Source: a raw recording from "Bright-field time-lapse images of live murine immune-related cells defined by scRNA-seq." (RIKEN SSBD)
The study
Single live mouse cells were filmed in bright field (Nikon Ti2-E, 20x objective), then isolated by an automated cell picker and profiled by single-cell RNA sequencing, which gave each cell its type. One set covers three cell lines (T cell, leukemia, hematopoietic progenitor); another covers primary CD4+ T, CD8+ T and B cells from blood.

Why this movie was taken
It is one of many recordings in a collection pairing live-cell images with sequencing-defined types, and was not chosen for any event. This cell was typed as the leukemia line; the three lines were imaged as a mixture (inferred from the file name). Single panel, greyscale transmitted light, one focal plane; no fluorescent marker, and brightness is optical contrast that depends on focus. 30 frames, 1 min apart, 0 to 29 min. The field is 32 x 32 µm, enlarged 4x to 0.08 µm per pixel, with fixed contrast and no averaging or dropped frames. The crop appears re-centred on the cell (inferred), so travel across the dish cannot be read. No treatment or control is recorded; medium, temperature and substrate are unknown.

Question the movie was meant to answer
What do the outline, internal texture and surroundings of this live cell look like over 29 min, and do they change?

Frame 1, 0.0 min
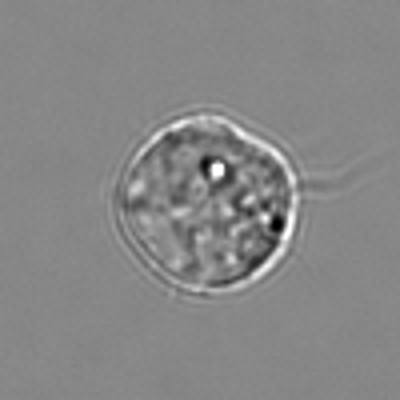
The system is a single mouse leukemia cell, a blood-lineage cell that grows without firm attachment. In such cells, cortical actin and myosin under the plasma membrane hold the body round against internal pressure, and local changes in that cortex or its membrane anchoring produce bulges, ruffles and thin protrusions. A large nucleus normally fills much of the volume, leaving mitochondria, vesicles and lipid droplets in the remaining cytoplasm. With no treatment recorded, the movie probes baseline behaviour: how the surface and organelles rearrange over 29 min before the cell is picked for sequencing.

The cell now looks intact, with a continuous, sharp margin around a nearly round body about 14 µm across. Its cortex is not uniform: a shallow dip separates a low bulge at the top from the adjacent shoulder, probably reflecting uneven tension. From the side nearest the dark granule, a faint, wavy process reaches at least 7 µm outward; it could be a membrane tether, a retraction fibre or a thin protrusion lying out of focus. The cytoplasm is granular, more coarsely on that same side. The strongly refractile body inside is probably a lipid droplet or dense vesicle; the dark granule may be similar at another focal depth. No nuclear boundary can be traced confidently, and one frame cannot establish viability or cell-cycle stage.

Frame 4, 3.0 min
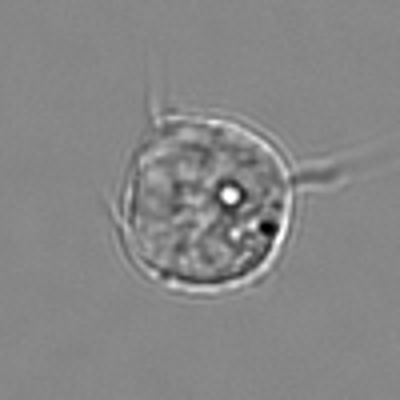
The cell is actively reshaping its surface, with the top as the most mobile region. The cortical dip deepens by 1 min, while a fine process about 3.5 µm long already stands on the neighbouring bulge. By 2 min the dip has smoothed out and that bulge is drawn into a pointed corner close to the process; by 3 min the corner has largely pulled back, leaving a longer thin process at its apex. Because a process was there before the corner rose, tension through an attached tether could have pulled the cortex outward, with recoil as the pull relaxed. Local actin-driven protrusion followed by actomyosin recoil remains equally possible. Other fine processes come and go, whereas the one near the dark granule persists and now looks thicker and straighter, perhaps partly through better focus. The opposite flank shows a doubled margin, probably a membrane fold or thin ruffle overlapping the body.

Inside, the refractile body moves steadily toward the dark granule, closing their projected gap from about 6.4 to 4 µm. Organelle transport, cytoplasmic flow or out-of-plane rolling could explain this; the nearly fixed granule argues against simple in-plane rotation.

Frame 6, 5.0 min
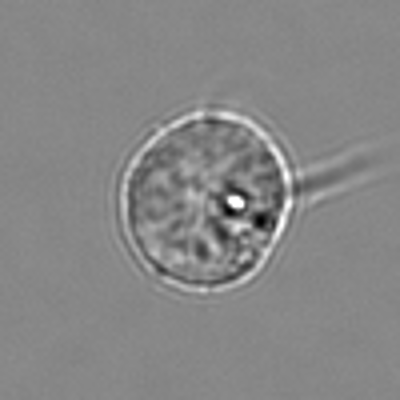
The cell is smoothing its surface while keeping one stable process. The top corner rounds off by 4 min, leaving only a small bead where its fine process stood. A new shallow flattening and blunt shoulder then appear above the persistent process, but fill out by 5 min. The doubled margin on the opposite flank also resolves into a single edge, consistent with a fold or ruffle being reabsorbed, though a focus change could contribute. Together these changes suggest cortical tension evening out around the body, with brief, local deformations rather than sustained blebbing or directed polarity.

The process beside the granule stays out through all of this, so it is probably stabilised by internal filaments or by attachment at its far end; its tip lies outside the field.

The refractile body and dark granule continue to approach, from about 4 to 2.5 µm apart. The granule now also moves inward from the margin, so it is no longer fixed, which makes shared cytoplasmic flow or cell rolling more plausible than transport of one organelle alone.

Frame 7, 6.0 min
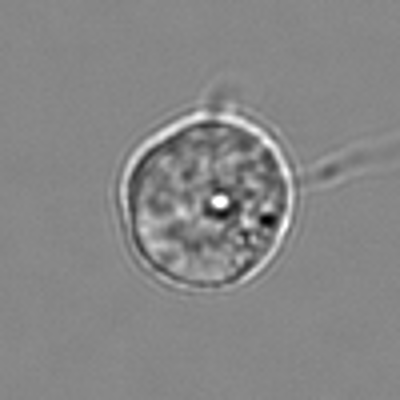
The cell resumes local surface activity at the top, where a faint, blunt process about 3 µm long now stands out. It is not the earlier corner returning: it lies about 4 to 5 µm round the margin from the bead left there, on the side nearer the persistent process, and a weak haze marked its place a minute ago. A second patch of cortex has therefore become active. Its softness suggests a thin ruffle or protrusion lying partly out of focus. The neighbouring flank flattens and leaves a low shoulder below it, while the rest of the body stays round, as expected if cortical tension or membrane anchoring varies locally. The persistent process remains out but now looks faint at its base, with a dark swelling just beyond; membrane or cytoplasm may be redistributing along it, or its base may have tilted out of focus.

Inside, the refractile body reverses by about 1.3 µm toward the cell centre while the granule shifts slightly back toward the margin, widening their gap from 2.5 to about 4 µm. The earlier approach was therefore not sustained, and these opposing motions weaken the idea of one shared cytoplasmic flow. Independent transport, or back-and-forth rolling with the two at different depths, fits better.

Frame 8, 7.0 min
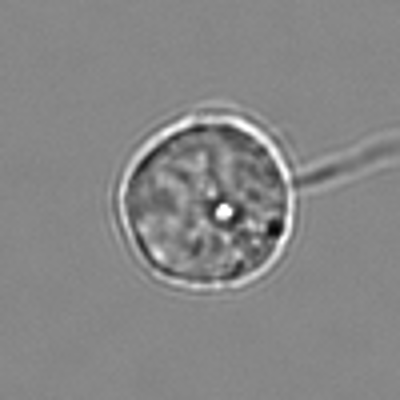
The cell flattens its top protrusion against the body and returns to a rounder shape, so this was another short-lived surface excursion. In place of the process, which stood about 3 µm out a minute ago, a low cap about 4 µm wide and 1 µm high lies along a slightly flattened stretch of margin, and the low shoulder on the neighbouring flank has filled out. This fits a weakly supported ruffle or protrusion folding down or being pulled back by cortical tension, although part of it could also have moved out of focus.

The persistent process now joins the body through a continuous dark core, without the isolated swelling seen at 6 min. Its contents may have spread along it, or its base may have tilted back into focus; either way, it was not detaching.

Inside, the refractile body and granule both shift about 0.8 µm in nearly the same direction, keeping their gap near 4 µm. This partly revives shared cytoplasmic flow or slight rolling, which the last note had disfavoured. In-plane rotation still fits poorly, because the near-central body moves almost as far as the peripheral granule while the process base stays put.

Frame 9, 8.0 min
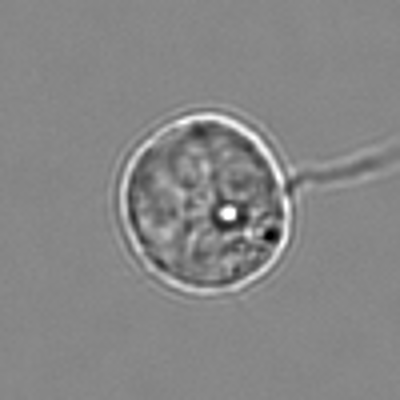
The cell is drawing its cortex inward where the persistent process joins it. The flank above the junction flattens, and the margin now dips at the base, with a rounded shoulder below it beside the granule. The process, nearly straight at its root a minute ago, bends sharply there before continuing outward. A tether under strong tension should pull the membrane out into a cone, so this inward dip and kink suggest a fairly slack, flexible process on a locally contracting or weakly supported cortex; tilting of the base out of focus could add to the effect.

Elsewhere, the low cap left at the top is no longer distinct and the margin there has rounded out, completing the return of that protrusion. The body is slightly narrower across the process side and longer at right angles to it, probably reflecting redistribution rather than volume loss.

The refractile body and granule each move only about 0.5 µm, closing their gap slightly to just under 4 µm, too little to separate flow from rolling. The finer cytoplasmic texture is extensively repatterned, which could reflect organelle motion or a small change in depth.

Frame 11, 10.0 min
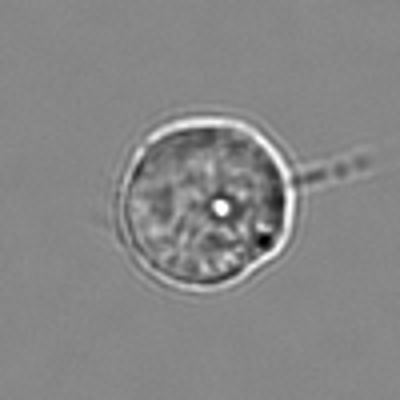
The cell's persistent process is losing its uniform calibre and breaking into beads. At 8 min it was a continuous, kinked strand; by 9 min it leaves the body straight, with a thin neck and swellings about 5 and 7.5 µm out. At 10 min it carries a dark root segment and two smaller beads about 1.7 µm apart, then fades. This resembles pearling, in which membrane tension overcomes weakened filament support in a tube, though packets of cytoplasm or tilting out of focus could contribute. The straightening and the disappearance of the basal dip argue that the slack inferred at 8 min did not last. Detachment is not shown.

The cortex remains locally uneven: the top flattens, a corner at the lower flank opposite the process smooths out by 10 min, and a shallow concavity then forms just below the granule. The body returns to nearly equal axes, about 14 µm, suggesting tension redistribution. The refractile body and granule diverge from about 3.8 to 4.4 µm, so the two do not share one uniform flow.

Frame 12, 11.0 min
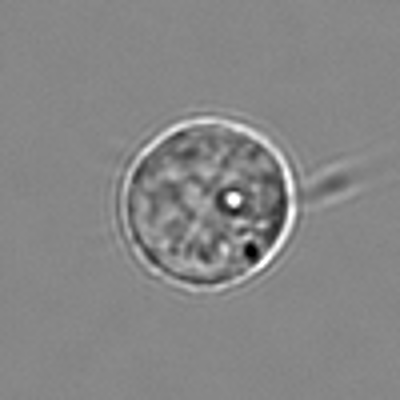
The cell restores tension balance around its cortex: the concavity below the granule fills out and the flattened top becomes rounded, leaving only a mild flattening on the upper flank opposite the process. The dip was therefore another brief deformation, probably erased by cortical remodelling or internal pressure.

The persistent process no longer shows separate beads. It appears as one broad, diffuse dark segment about 2 µm long, with a faint base. Swellings could have merged or spread, but the soft, doubled flanks favour tilting out of focus, so pearling remains unproven and the faint base does not establish detachment.

Inside, the refractile body and granule move in opposite directions by about 1.2 and 1.3 µm, yet keep their 4.4 µm gap, turning their connecting line by roughly 30°. The granule and process base shift the same way around the margin, so slight cell rotation may contribute. The body moves outward from the centre, however, so in-plane rotation alone cannot explain this; local swirling, independent transport or out-of-plane rolling could.

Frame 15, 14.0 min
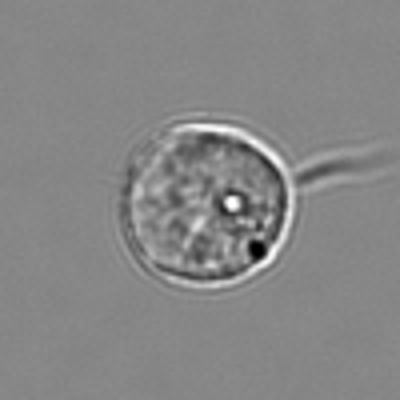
The cell deforms at two opposite sites and then partly recovers. At the base of the persistent process, the cortex is drawn into a blunt corner by 12 min and a sharper one by 13 min, flattening the adjacent flanks. By 14 min the corner has rounded off and the process is a continuous, gently curved strand. This would fit tension transmitted along the process and then relaxed, though local cortical contraction could give the same shape. The recovered continuity further weakens the case for pearling.

On the flank facing away from it, the cell extends a second, faint process, about 3 µm long at 12 min and 4.5 µm at 13 min. By 14 min it is no longer visible, and a thin, low-contrast crescent borders the body there. This could be a shallow bleb, with membrane lifted off the cortex, or a ruffle overlapping the edge; retraction of the process into it is only a guess.

Inside, the refractile body and granule end near where they began, about 4.2 µm apart, so surface activity outpaces net movement of these two organelles.

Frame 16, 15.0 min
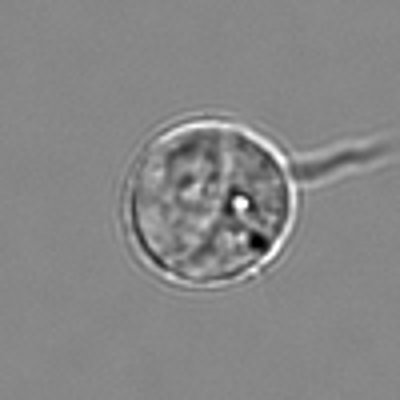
The cell reabsorbs or lays flat the membrane on the flank facing away from the process. The pale crescent there has gone within a minute and the body edge is mostly a single round contour, though still faint above. Such quick recovery fits a shallow bleb regaining its actin cortex or a ruffle folding back, but a small change in depth could also hide it. The cortex stays locally active, flattening slightly above the process and forming a tiny bead and notch just below the granule.

The persistent process stays attached, now with a broader root and a gentle bend, so it is not being pulled taut.

Inside, the refractile body moves about 0.7 µm toward the process side and the granule about 0.6 µm along the margin, narrowing their gap from 4.2 to 3.4 µm; they still do not move as one. A pale, curved band now runs from the top past the refractile body, possibly part of the nuclear boundary, with the nucleus on the far side and organelles gathered near the process. It was not traceable a minute ago, so this remains tentative.

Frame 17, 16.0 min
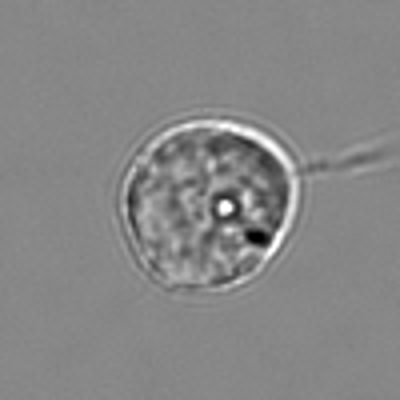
The cell is again drawn toward its persistent process. Its cortex forms a blunt corner at the base with flattened flanks on either side, while the process narrows, straightens and keeps a small dark thickening about 2 µm out. This repeats the 12 to 13 min shape and fits tension along the process returning after a slack minute, although local cortical contraction, or tilting of the process, could also narrow and fade its base. A second corner appears at the lower flank opposite the process, beside a flattened stretch of margin, so the cortex is deforming at more than one site.

Inside, the refractile body moves back about 1.2 µm, away from the process side, while the granule shifts only about 0.4 µm and looks elongated. Their gap stays near 3.4 µm, but the line joining them turns by roughly 20°, so local swirling or out-of-plane rolling fits better than uniform flow. The pale curved band is no longer traceable, which weakens its reading as a nuclear boundary.

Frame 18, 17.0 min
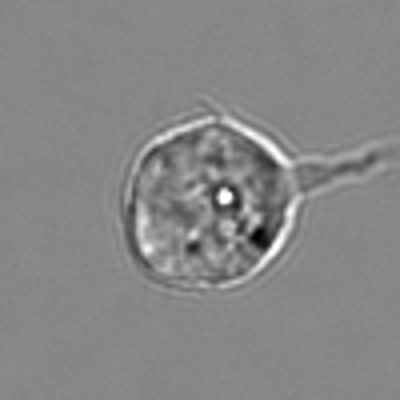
The cell is now pulled into corners at two sites, the base of its persistent process and the top, and the cortex between them is almost straight. At the process base the narrow neck has become a cone about 2.5 µm wide that tapers outward, and the sharp body margin fades across the junction. This is the shape expected when a tube pulls on membrane and cortex, so it strengthens the case for returning tension. Cytoplasm pushed into the root, or the base tilting into focus, could also broaden it; the wavy outer stretch suggests the process is not simply taut.

The top corner carries a fine process about 2 µm long, close to where the blunt protrusion stood at 6 min but several µm from the corner of the first minutes, so that patch of cortex may be recurrently weak or attached. The lower corner has rounded out, and the far flank beside it bows outward over a pale crescent about 5 µm long, probably a shallow bleb or overlapping fold.

Inside, the refractile body moves about 0.9 µm toward the top while the granule barely shifts, widening their gap to about 4.2 µm. This favours local movement over whole-cell rotation.

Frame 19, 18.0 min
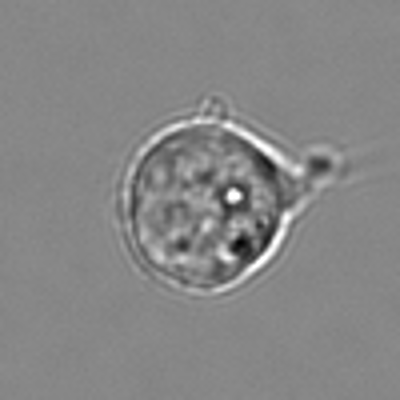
The cell is gathering material at the root of its persistent process. The cone seen a minute ago is now broader and merges with the body, ending in a dark, rounded knob about 2 µm across, and the strand beyond it is only faint outlines. Cytoplasm or membrane drawn back along the process could pool there, as could material pushed out from the body, although the outer strand may simply have tilted out of focus. The faint outlines give no sign of detachment. Inside the cone, a curved dark line continues the round body contour, perhaps a cortex left behind where membrane was pulled away.

The top corner has relaxed, and its fine process is replaced by a loop-like bump about 2 µm wide, probably a small bleb or folded protrusion. The opposite flank has rounded too, so tension now shows mainly around the process.

The refractile body moves about 0.6 µm toward the process while the granule moves about 1.6 µm inward from the margin, almost oppositely. This again argues against uniform flow; out-of-plane rolling or local swirling remains possible.

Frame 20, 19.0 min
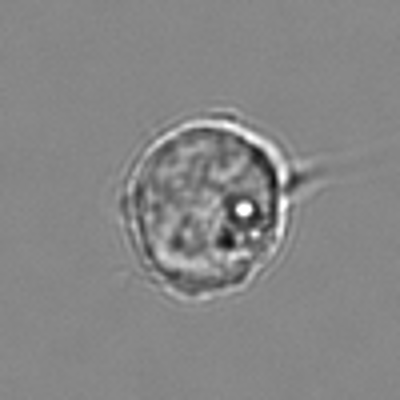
The cell takes back the cone at the root of its persistent process and restores a rounded margin there within a minute. The edge now lies close to the curved inner line seen at 18 min, which supports that line being a retained cortex onto which the lifted membrane has settled; tilting of the cone out of plane could look similar. The dark knob is gone, leaving a short, dark root and a very faint strand beyond, which still reaches outward. The strand has faded further, to roughly a tenth of its contrast at 17 min, so the knob's contents more probably returned to the body than spread outward, unless the strand has also tilted out of focus.

At the top, the loop has flattened to a low crescent, as expected if a small bleb or fold is being reabsorbed. Deformation now shifts to the lower side, where the margin dips beneath the granule and bulges slightly beside it.

The refractile body moves about 1.4 µm toward that flank while the granule moves about 1.1 µm inward, narrowing their gap from 3.9 to 2.8 µm. The body's broader dark rim suggests a change in depth, so out-of-plane rolling remains plausible.

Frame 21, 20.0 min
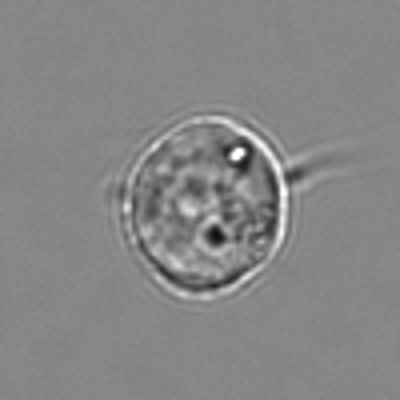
The cell's refractile body appears to make one fast, long step, by far the largest organelle displacement so far. It travels about 4.4 µm in a minute, from beside the granule to just beneath the cortex at the upper flank, while the granule shifts only about 1 µm, so their gap opens from 2.8 to 6.7 µm. The fine granules near the lower margin also move little, which disfavours a roll of the whole cell and fits local transport better: carrying the body this far by rolling would take a turn of nearly 40° or more. The still process base is weaker evidence, because a roll about the process's own axis would leave it in place. Microtubule motors easily reach this speed; in living human cells dynein runs at about 1.2 µm/s, for 2 to 3 µm at a time [PMC13016606]. A strong local flow is also possible, and so is a second droplet coming into focus as the first leaves it. The granule's new pale ring suggests that its depth or the focus also changed.

The cortex meanwhile evens out: the dip below the granule fills and the top crescent disappears, probably reabsorbed. The process remains attached with a dark root about 3 µm long, and a faint fringe on the opposite flank may be a new thin protrusion.

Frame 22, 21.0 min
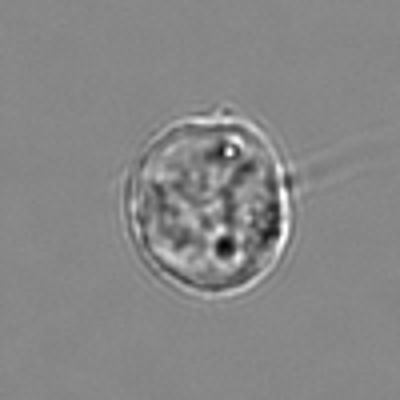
The cell holds its refractile body near the cortex after the fast step. The body shifts only about 0.7 µm, toward the top, so the previous minute's displacement was a burst followed by a near pause. This is how motor-driven cargo often behaves, but does not exclude a brief local flow or a second droplet. Its smaller bright core, dark ring and adjacent crescent suggest a changed depth or a neighbouring vesicle. The granule moves about 1.1 µm the opposite way, toward the lower margin, widening their gap from 6.7 to 7.6 µm, so the two still behave independently.

The surface becomes active again at the top: the cortex flattens and bears a bead-like protrusion about 1 µm tall, at the site of several earlier excursions, which supports a recurrently weak or attached patch. On the opposite flank from the process, the fringe gives way to a doubled margin, probably a thin fold lying against the body.

The persistent process keeps only a small dark spot at its base, with pale, widely spaced outlines beyond. It has probably tilted out of focus, and detachment is not shown.

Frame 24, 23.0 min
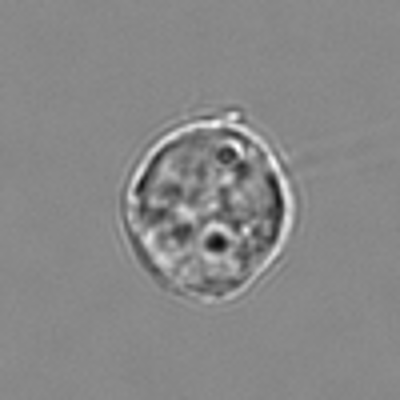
The cell keeps remodelling its cortex, shifting the deformation from the top to the lower side. By 22 min the top bead is no longer visible and the lower margin is drawn into a blunt corner beside a shallow concavity on the process side. By 23 min that concavity has straightened, and a bright bead about 1.5 µm wide stands at the top again, further support for a recurrently active patch. On the lower flank opposite the process, a thin grey crescent now separates two edges, probably a shallow bleb or overlapping fold.

The persistent process has lost its dark root, leaving pale outlines that fade further by 23 min. Tilting out of focus remains likeliest, but detachment or thinning can no longer be excluded.

The refractile body stays beneath the upper cortex, so its burst has not resumed; its gap to the granule widens to about 8.7 µm, then narrows to 7. Its bright core dims and darkens, probably from a depth change, making it look more like the granule and modestly supporting the early idea that they are similar organelles at different depths.

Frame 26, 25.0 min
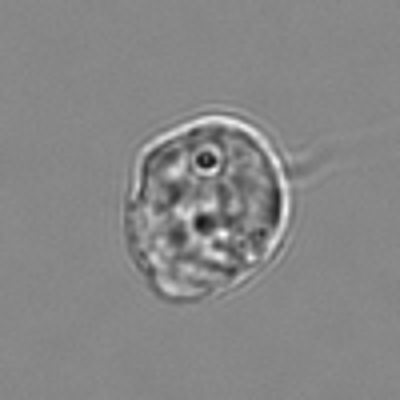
The cell shifts its main surface activity to the side away from the persistent process. At 24 min the lower margin becomes faint and broken, and by 25 min a rounded lobe nearly 5 µm wide stands out there, with oblique dark lines at its base. A broad bleb whose membrane has lifted from the cortex would give the smooth outline, while the lines fit ruffles or folds overlapping the body; a tilt of this flank out of focus could contribute. The top bead shrinks to a corner and is gone by 25 min, while the flank opposite the process flattens between two shoulders.

The persistent process regains a short, dark, wavy root, so detachment at the body is now unlikely. The strand beyond stays as faint as at 23 min, far weaker than in the first 18 min, so it has either thinned or remains out of focus.

Inside, the granule moves inward about 2 µm in the first minute and then nearly stops, whereas the refractile body moves mainly in the second, about 1.6 µm. Their gap narrows from 7 to 5 µm, but the staggered timing still argues against one shared flow. The body's renewed dark core and pale ring probably reflect another depth change.

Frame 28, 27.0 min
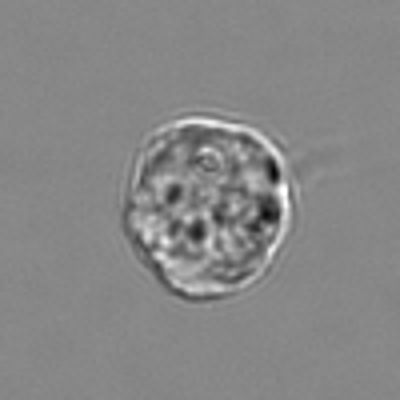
The cell absorbs its lobe into a rounder outline, mostly by filling out the neighbouring flank. At 26 min a notch still marks the junction; by 27 min the flank has swelled to meet the lobe and the contour is smooth. The lobe therefore did not simply retract. Its pale, organelle-poor interior, with a curved line beside it, fits a bleb whose cortex is re-forming, though a flattened fold remains possible. The shoulders opposite the process also round off, so tension is evening out.

The refractile body loses its dark core by 26 min, leaving a faint ring that barely moves sideways. The granule stays dark and shifts only about 0.8 µm, so the body probably changed depth relative to it rather than the whole cell refocusing. Beside the process, a diffuse dark band under the cortex is replaced by two compact dark patches with a bright point in the margin between them; these could be vesicles or a local cortical infolding. The process fades again but remains visible, and probably lies out of focus.

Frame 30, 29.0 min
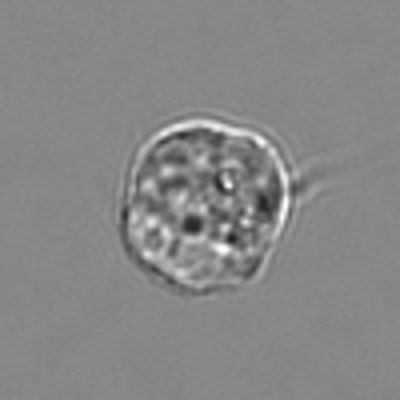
The cell keeps reshaping its cortex to the end. The rounded lobe flattens into a straighter lower margin, with a blunt corner on the process side by 29 min. Its interior stays pale but gains texture, consistent with a bleb being drawn back as its cortex re-forms, though a fold remains possible.

The refractile body moves about 2 µm inward and toward the process side, roughly 1 µm each minute, and regains its bright core, probably by changing depth again. The granule ends only about 0.7 µm away, narrowing their gap from 5.3 to 4.7 µm. The process base shifts the same way round, so slight cell rotation may contribute, but the body turns too far for rotation alone. The paired dark patches merge into a diffuse band, then shrink, which argues against two stable vesicles.

The process regains its dark root, and its strand can still be followed to near the field edge, so it outlasts every other protrusion seen. The strand has stayed far fainter since 19 min than it was for most of the movie before then, either thinner or lying out of focus. Over 29 min the cell remains about 13 to 14 µm across and nearly round, without division, sustained blebbing or lasting polarity.

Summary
The leukemia cell holds a nearly round body through a balance of internal pressure and cortical actomyosin tension, a mechanism known from other work and not labelled here. Local imbalances were brief: a corner rose beside a fine process and recoiled at the top by 3 min, and a blunt protrusion a few µm away stood out at 6 min and lay flat by 7 min. The root of the one lasting process was drawn into corners at 12 to 13 and 16 min, then into a cone with a dark knob at 17 to 18 min that was gone by 19 min. A lobe, probably a bleb, formed by 25 min and merged into the outline by 27 min. The process stayed traceable to the end, but its strand faded at 18 to 19 min and remained faint.

Inside, the refractile body wandered, appeared to jump about 4.4 µm from 19 to 20 min, and ended only about 1 µm from its starting position. The dark granule ended nearly 7 µm from its marginal start, well inside the cell. The cell neither divided nor visibly broke down.

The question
The movie answers the question partly. The outline stays nearly round, about 13 to 14 µm across, but changes locally from minute to minute: dipped at 0 min, smooth at 11 min, cornered at 16 min and uneven at 29 min. Two of three other leukemia-line recordings show elongated, strongly reshaping cells, so this roundness is not a fixed feature of the line. The internal texture clearly rearranges; the refractile body's jump at 20 min and the granule's inward position at 20 and 29 min show this best. The surroundings stay empty except for the process and brief thin protrusions, with no neighbouring cell in the crop. Organelle identity, the nuclear boundary and the far end of the process remain unresolved. One focal plane also cannot separate some shape and texture changes from rolling or tilting, and re-centring hides migration.

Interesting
1. The cell keeps one process while other protrusions vanish within minutes. It could be an adhesive tether, a retraction fibre or a uropod-like extension. Its strand faded as the cone at its root came and went, perhaps by losing material to the body, perhaps by leaving focus. Its persistence is fairly certain, its identity and the cause of the fading are not. The beads at 9 to 10 min fit pearling, which a sudden rise in tension can induce in membrane tubes [PMC9950420], but were not sustained. Actin, tubulin and membrane labels, fast z-stacks, a wider field and laser cutting of the strand would test for filaments, thinning, attachment and tension.

2. The granule leaves the margin in two inward steps, at 17 to 20 and 23 to 24 min, with a partial return between them, while the refractile body makes one fast excursion. This suggests separate transport, perhaps by microtubule motors. I am fairly confident of the granule's displacement, but a second droplet could mimic the jump, and rolling about the process axis is disfavoured, not excluded. Lipid and lysosome dyes, fast z-stacks and nocodazole would help.

3. The cell repeatedly deforms at one stretch of the top (6 to 7, 17 to 19, 21 and 23 to 24 min), perhaps at a weakly anchored cortical patch; the corner of 2 to 3 min arose about 4 to 5 µm away and is a separate site. Confidence is low to moderate, because rotation could bring different patches there. Imaging labelled ezrin, actin and membrane in 3D, with blebbistatin or ezrin inhibition, could test this.

